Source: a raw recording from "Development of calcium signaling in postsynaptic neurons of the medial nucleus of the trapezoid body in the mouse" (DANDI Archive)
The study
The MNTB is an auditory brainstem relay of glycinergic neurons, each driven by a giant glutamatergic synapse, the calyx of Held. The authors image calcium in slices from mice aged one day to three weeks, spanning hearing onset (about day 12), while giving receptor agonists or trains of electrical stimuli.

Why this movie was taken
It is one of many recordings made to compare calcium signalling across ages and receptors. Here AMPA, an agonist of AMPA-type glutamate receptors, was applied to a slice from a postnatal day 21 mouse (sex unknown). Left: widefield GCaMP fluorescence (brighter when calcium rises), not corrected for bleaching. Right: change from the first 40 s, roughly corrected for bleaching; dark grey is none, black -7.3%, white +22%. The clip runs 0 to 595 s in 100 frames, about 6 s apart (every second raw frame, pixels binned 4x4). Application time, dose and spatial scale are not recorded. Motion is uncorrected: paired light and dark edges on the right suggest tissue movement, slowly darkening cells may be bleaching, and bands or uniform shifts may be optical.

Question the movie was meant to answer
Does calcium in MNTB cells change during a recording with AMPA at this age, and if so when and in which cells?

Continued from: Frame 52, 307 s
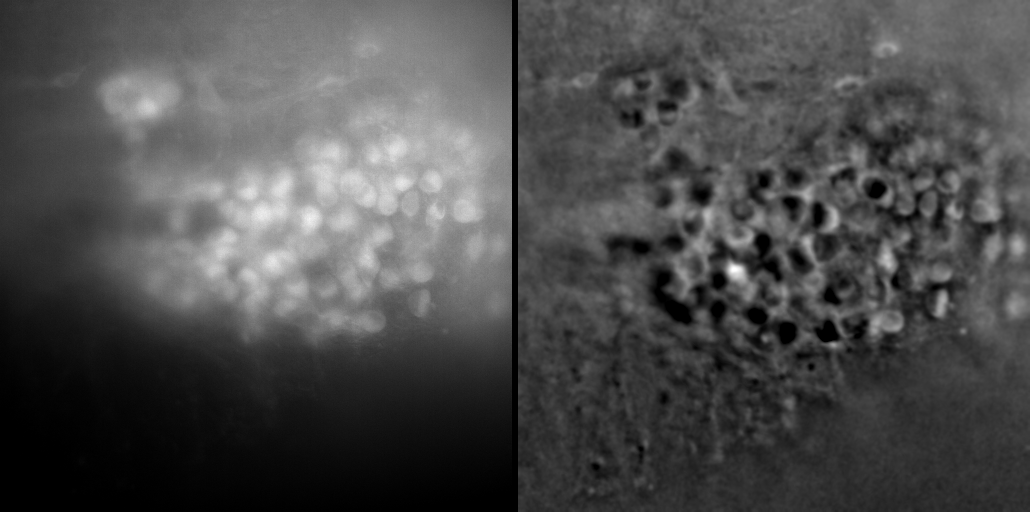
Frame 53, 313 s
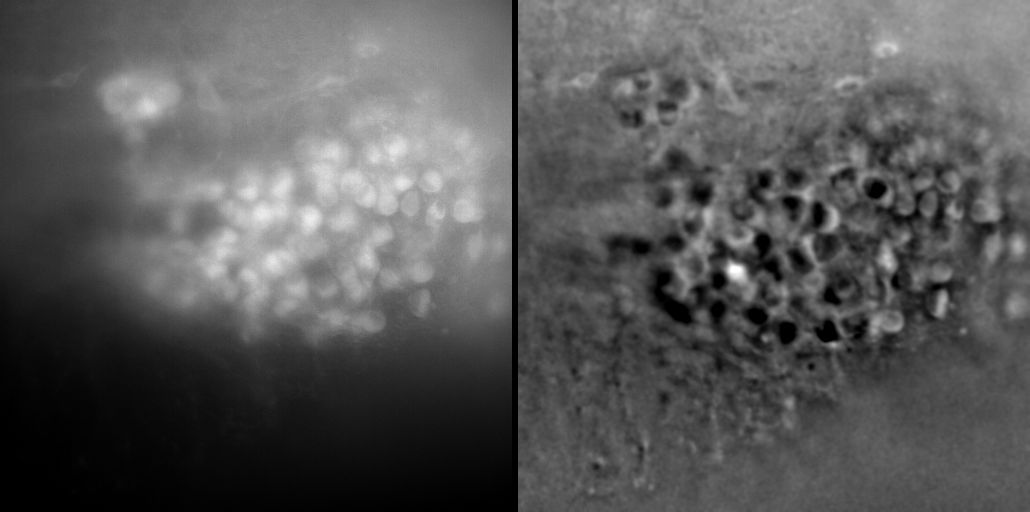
The candidate neuron inside the main field goes on brightening, by another 2% from 307 to 313 s, so a calcium rise is now more convincing. The change is confined to the same compact part of its soma, the edges of its neighbours stay fixed, and nearly every other neuron in the nucleus is unchanged. Calcium entry still exceeds clearance in this cell, as mild depolarization or repeated firing would cause. The step is easily missed by eye because the spot is already near the top of the display range. Its brightness before the rise may still be partly an edge left by the tissue shift, but a fixed edge would not keep gaining.

The tissue above and below the nucleus lightens abruptly at this step, reversing the darkening at 307 s, while the nucleus hardly changes; this is the optical flicker again. The swelling near the small cluster and the small cell above the main field lighten with it, so their fading at 307 s was mostly not calcium clearance. The far-end responders show no renewed rise, and no further MNTB neuron clearly joins in.

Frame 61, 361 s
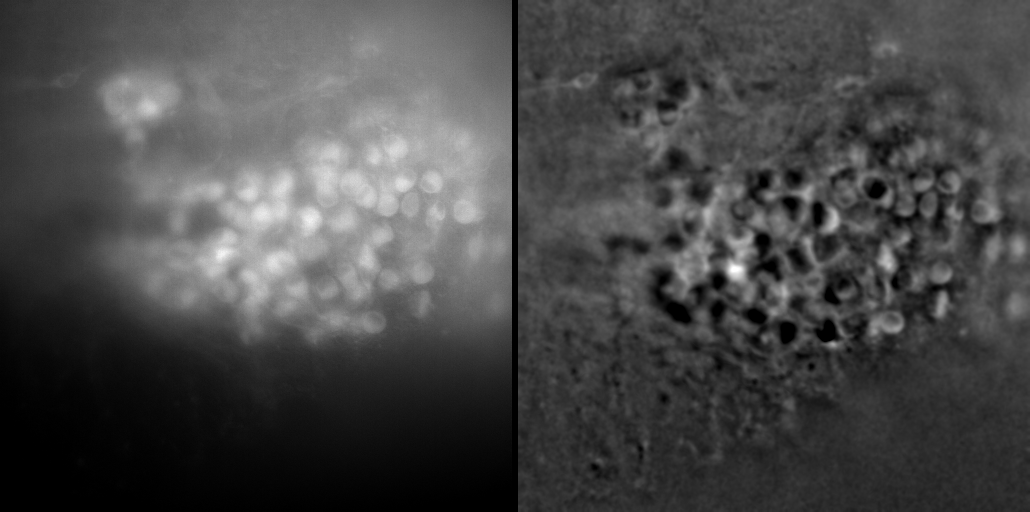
Calcium rises slowly in a small group of MNTB neurons at the end of the main field nearer the small cluster, around the candidate cell. The candidate itself peaks at about 325 to 337 s, some 7% above its level at 276 s, and is already falling by 361 s. As it turns, a soma just above it climbs by about 7 to 8% from 313 to 349 s and then holds, and fainter, blurred patches on the small-cluster side lighten too. The slice is nearly still until about 350 s, so calcium entry in one cell after another is likelier than a shared optical change, although a local focus drift could contribute.

These slow events last longer than the far-end neurons' quick rise and fall. They would fit mild AMPA-driven depolarization with entry slightly exceeding clearance, perhaps because drug reaches this end late. Widefield blur, including light from deeper cells, leaves the exact number of responders uncertain.

The abrupt darkening at 361 s affects the tissue above and below the nucleus, not the nucleus, and is optical. The far-end responders show no clear second rise, and the somata of the small cluster show no convincing response.

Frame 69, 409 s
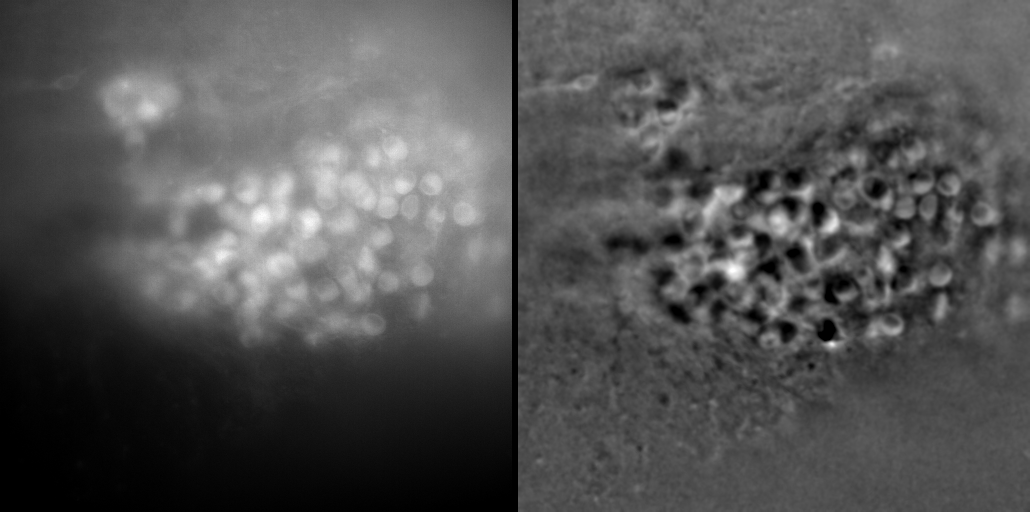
A new calcium rise begins in the MNTB, most clearly in a neuron deeper in the main field and on the far-end side of the bright candidate. Its soma creeps up from about 385 s, then brightens by roughly 4% between 397 and 409 s, when it also becomes one of the brightest cells in the raw signal. The nucleus as a whole and the tissue beyond its ends gain about 1% over the same two frames, but this neuron outgains them, so calcium entry is likely.

The candidate and the soma just above it first complete a decline: the candidate loses about 5% from 361 to 397 s, as expected if clearance exceeds entry. Both then start to rise again by 409 s. Several cells turning upward together fits a shared drive, such as AMPA-driven depolarization or network input, better than independent drift, though spontaneous activity remains possible.

An elongated patch at the field's upper edge, perhaps overlapping cells, brightens by 379 s and stays light, and a small soma at the lower border gradually lightens too. The slice shifts between about 367 and 385 s, when dark patches shrink and edges rearrange, so movement or focus may explain these two.

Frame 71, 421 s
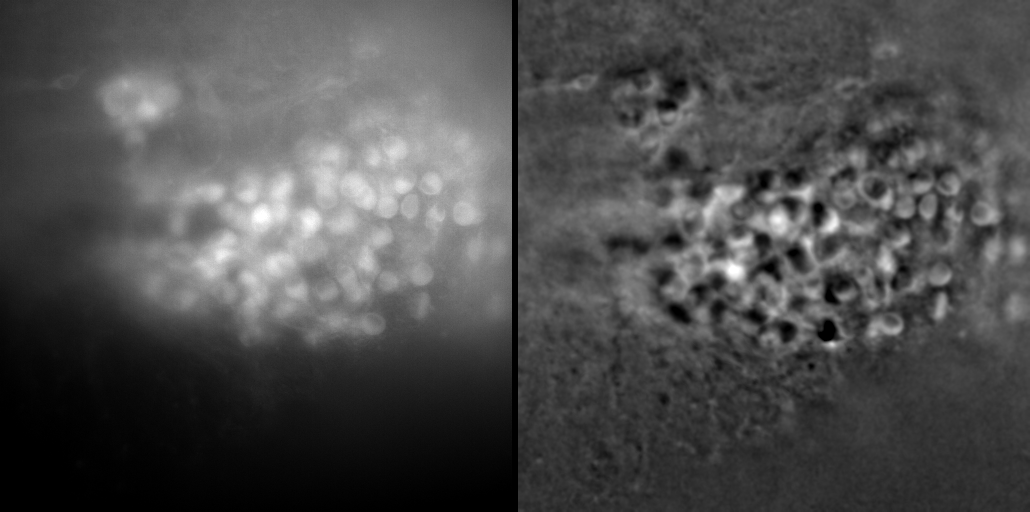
The calcium rise in the MNTB strengthens and begins to recruit more neurons. The deeper neuron gains nearly 3% more from 409 to 421 s and remains among the brightest cells in the raw signal. The candidate cell regains a further 2% or so, and several other somata start to brighten: one just beside the deeper neuron, one lower in the central field, and some toward the far end. The nucleus as a whole climbs by about 1%, and the tissue beyond its ends rises with it. Calcium entry therefore exceeds clearance in many cells at once, as AMPA-driven depolarization or repeated firing would cause, but the frames cannot show which.

Edges around these cells stay nearly fixed, so movement does not explain the gain, although slow focus drift may add to the contrast of individual somata. The sudden darkening of the tissue above and below the nucleus at 421 s is the optical flicker and does not touch the nucleus.

The light patch at the field's upper edge persists without clear growth. The two earlier far-end responders show no clear second rise beyond the background, and the small cluster shows no convincing response.

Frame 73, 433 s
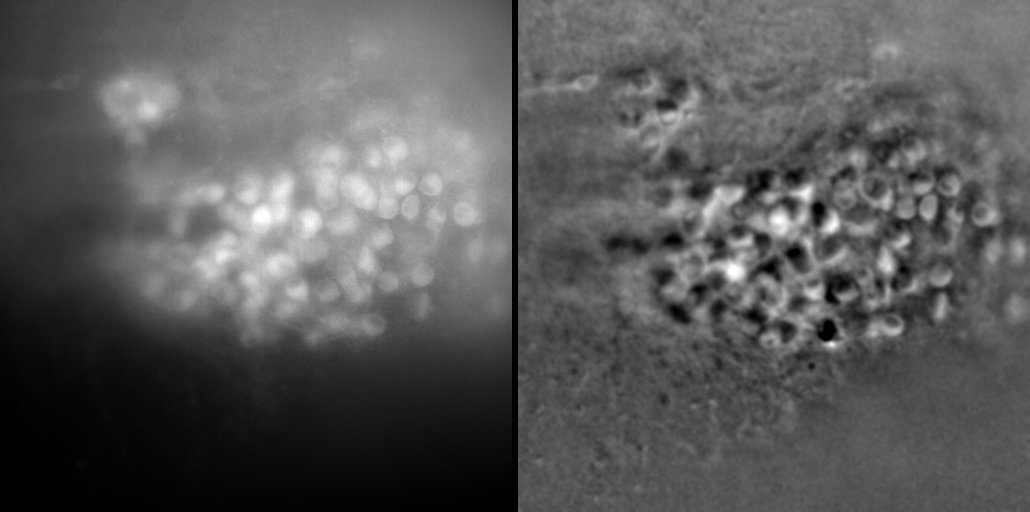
Calcium keeps rising in newly recruited MNTB neurons while the first of them, the deeper neuron, levels off. From 421 to 433 s a soma lower in the central field gains more than 4%, and a soma beside the deeper neuron and another at the far end, next to the second early responder, each gain 2 to 3%. Their neighbours barely change, so these are local rises and not a change in light. The responses are staggered, with different cells starting and turning over at different times, as expected if each has its own balance of depolarization, potassium currents and clearance.

The deeper neuron stays white with little further gain, so its entry and clearance seem to be near balance. It has been high for about 24 s since 409 s, by which age the early far-end responders were already dimming, which suggests lasting depolarization or repeated firing.

The abrupt lightening of the tissue above and below the nucleus at 433 s is the optical flicker. The bright candidate stays high. The somata of the small cluster and the two early far-end responders show no convincing new rise of their own.

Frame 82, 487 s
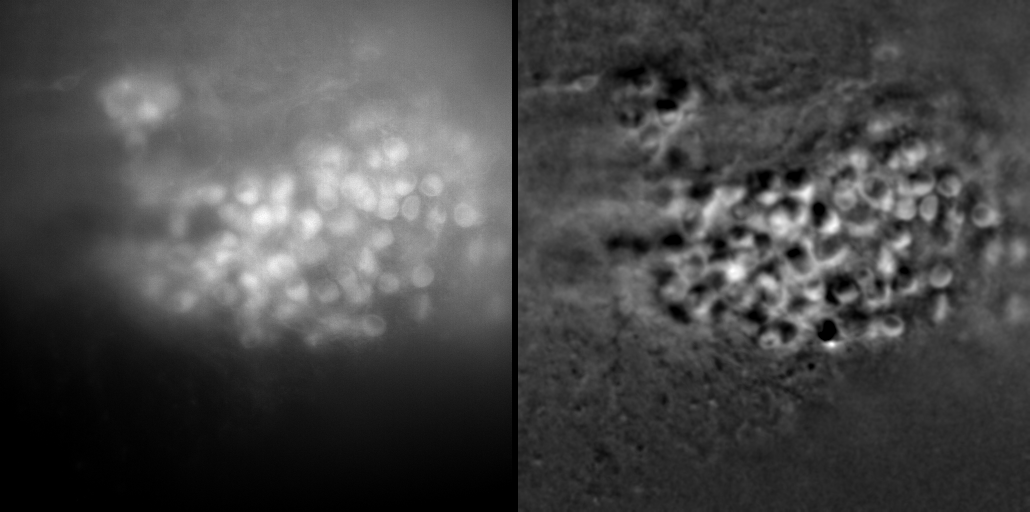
The MNTB calcium rise peaks at about 439 to 445 s and then clears. At the peak at least six somata, spread from the candidate's end through the central field to the far end, have brightened beyond their surroundings, and the nucleus as a whole is nearly 4% brighter than at about 390 s. The soma low in the central field shows the largest gain, about 12%. Most of these cells, including the deeper neuron, fade from about 450 s, so clearance by pumps, exchangers and mitochondria now outpaces entry as depolarization or firing wanes.

The sequence does not turn over everywhere at once. A broader patch in the lower centre and several upper somata toward the far end go on brightening to about 457 to 470 s, then dim by 487 s as well. Such late joiners argue against a single change in light and suit recruitment cell by cell, by drug spread or by activity. Dark patches also shrink and light edges reshape in the central field, so slow focus drift contributes to individual outlines.

The abrupt darkening above and below the nucleus at 487 s is optical. The bright candidate fades slightly. The small cluster shows no convincing response.

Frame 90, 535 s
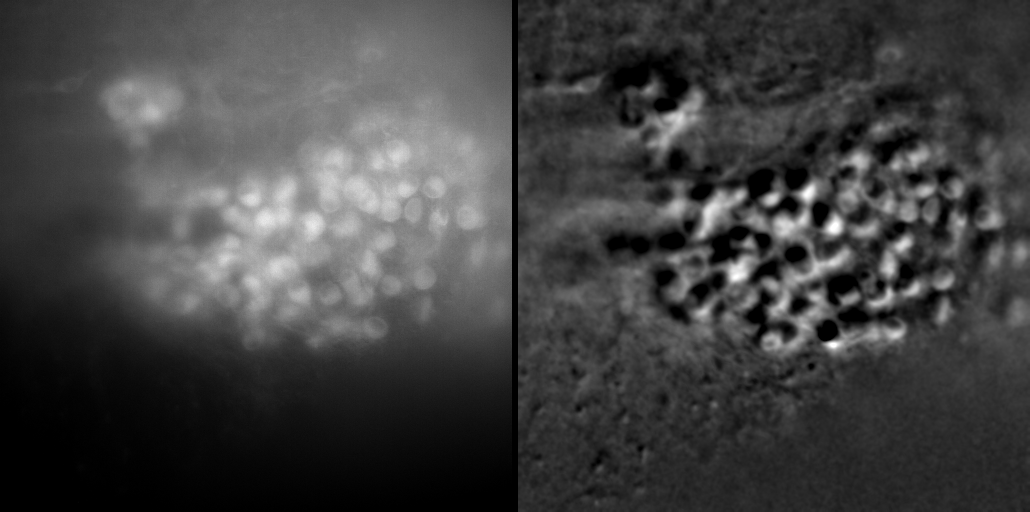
The MNTB neurons show no new calcium rise; the wave of activity seen around 445 s goes on clearing while the slice moves. The cells that took part, in the central field and toward the far end, lose another 4 to 6% by 535 s, more than most of the tissue around them. This is what continued removal of calcium by pumps, exchangers and mitochondria would produce, with bleaching adding to it. The upper far-end somata that had lightened late fade with the rest, consistent with a transient.

The somata and the small cluster also drift steadily in one direction, most at 529 s, so dark patches deepen across the main field, each on only part of a soma. These crescent shapes come mainly from displacement and not from local calcium. A compact spot beside a dark soma in the central field whitens as a movement edge would. The bright candidate becomes less compact, which could be clearance or displacement.

The lightening at 505–511 s and its reversal by 517 s are confined to tissue above and below the nucleus, so they are again the optical flicker.

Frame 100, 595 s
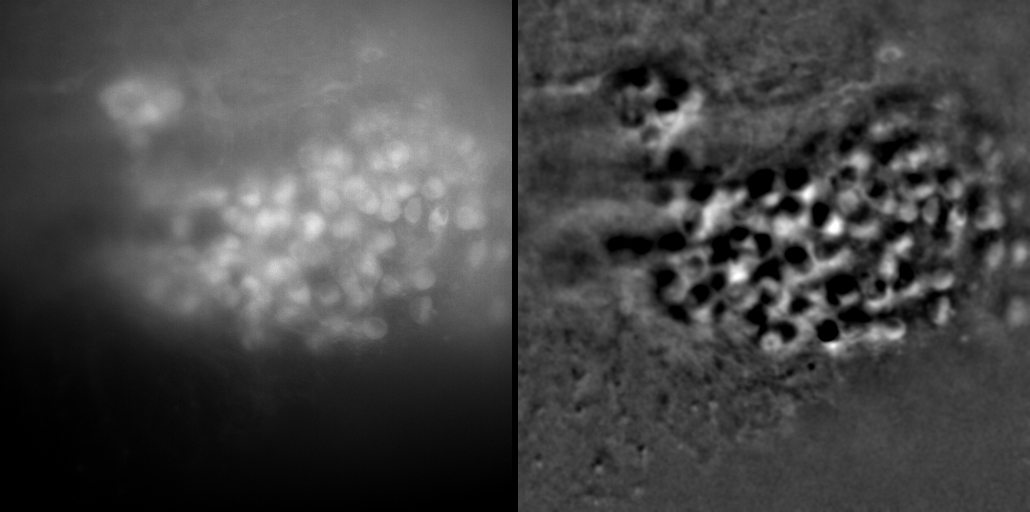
The MNTB neurons end the recording without a convincing new calcium rise. The slice keeps drifting until about 577 s, then slips partly back in the last two or three frames. Many somata look half dark as a result, and outlines soften in the middle of the nucleus, while far-end somata and the small cell above the main field stay as crisp as before or slightly crisper. Displacement and tilt fit this better than calcium clearance across many neurons.

The compact spot in the central field brightens a little more early on, then holds beside its dark neighbour, as a movement edge would. The earlier responders show no clear second rise.

Across the movie, calcium therefore rises in two main episodes. Around 240–270 s, two far-end neurons respond within a diffuse rise of the surrounding tissue. From about 391 to 487 s, a staggered wave passes through at least six neurons. A smaller group near the small-cluster end responds between them, at about 300–380 s. Strong potassium currents, receptor desensitization and fast clearance may keep these responses small and brief at P21, but without an application time they cannot be assigned to AMPA with certainty, and movement could hide weaker ones.

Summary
MNTB principal neurons are glycinergic relays normally driven by a calyx of Held. AMPA can bypass the calyx, depolarizing them and opening calcium channels, while potassium currents, receptor desensitization and calcium clearance limit the rise. At first no soma brightened as a whole. From about 54 s the slice shifted, giving somata paired edges and bringing far-end neurons into sharper focus. From 162 to 190 s the whole nucleus brightened evenly by about 2.5%, which could be weak calcium entry or optics. Abrupt steps that lighten only the tissue above and below the nucleus recur throughout and are optical.

From 240 s calcium rose in the tissue as a whole, by about 4% in the nucleus and more above it, peaking at 252–258 s and largely gone from the nucleus by about 280 s. Within it, two far-end neurons and a process beside the small cluster brightened; the neurons dimmed by 258–276 s. After a focus change at 276–288 s, a cell near the small-cluster end rose at about 300–337 s, followed by a neighbour. From about 391 s a staggered wave recruited at least six neurons, peaked at 439–445 s, later in some, and was fading by 487 s. Later movement obscured further responses.

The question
Calcium very probably changes, in two main episodes. Around 240–276 s two far-end neurons rise and fall while cell edges stay fixed, within a diffuse rise that barely involves the small cluster's somata and so is not simply brighter light. From about 391 to 487 s the deeper neuron and at least five others, in the central field and far end, brighten by roughly 7 to 12% one after another and then fade. A smaller group near the small-cluster end responds at about 300–380 s. No small-cluster soma responds convincingly.

The movie does not show that AMPA caused these events, because the application time is unknown. A DHPG recording from the same animal shows neither the diffuse rise at 240–258 s nor a comparable wave at 391–445 s. In AMPA recordings from another P21 mouse and from a P14 mouse, somata and tissue brighten together between about 156 and 198 s. These support an AMPA effect without proving it. The many dark somata at 595 s mostly reflect displacement, perhaps with bleaching, and not falling calcium.

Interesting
1. The diffuse rise at 240–258 s is strongest outside the nucleus and includes a process with a ring-like swelling. It may come from glia, dendrites or axons, which respond to AMPA or to transmitter it releases. Confidence is high for the signal, low for identity. Cell-specific GCaMP, and repeating AMPA with its antagonist NBQX and with tetrodotoxin, would test this.

2. The first far-end neuron responds for about 20–25 s, whereas the later neurons rise slowly over 30–50 s, one after another. Neurons may differ in potassium currents, calcium buffering or drug access, or may receive activity from one another. Confidence in the staggered order is moderate, in its cause low. Motion-corrected volumetric imaging with patch recordings and timed local AMPA puffs could separate these.

3. The slice shifts from about 54 s, before any convincing calcium rise. Swelling from AMPA-driven ion and water entry is unlikely, because early movement brings the main field and small cluster slightly closer together, and the DHPG slice drifts too. Bath flow or mechanical drift is more likely. Vehicle application and inert tracer beads would test this.

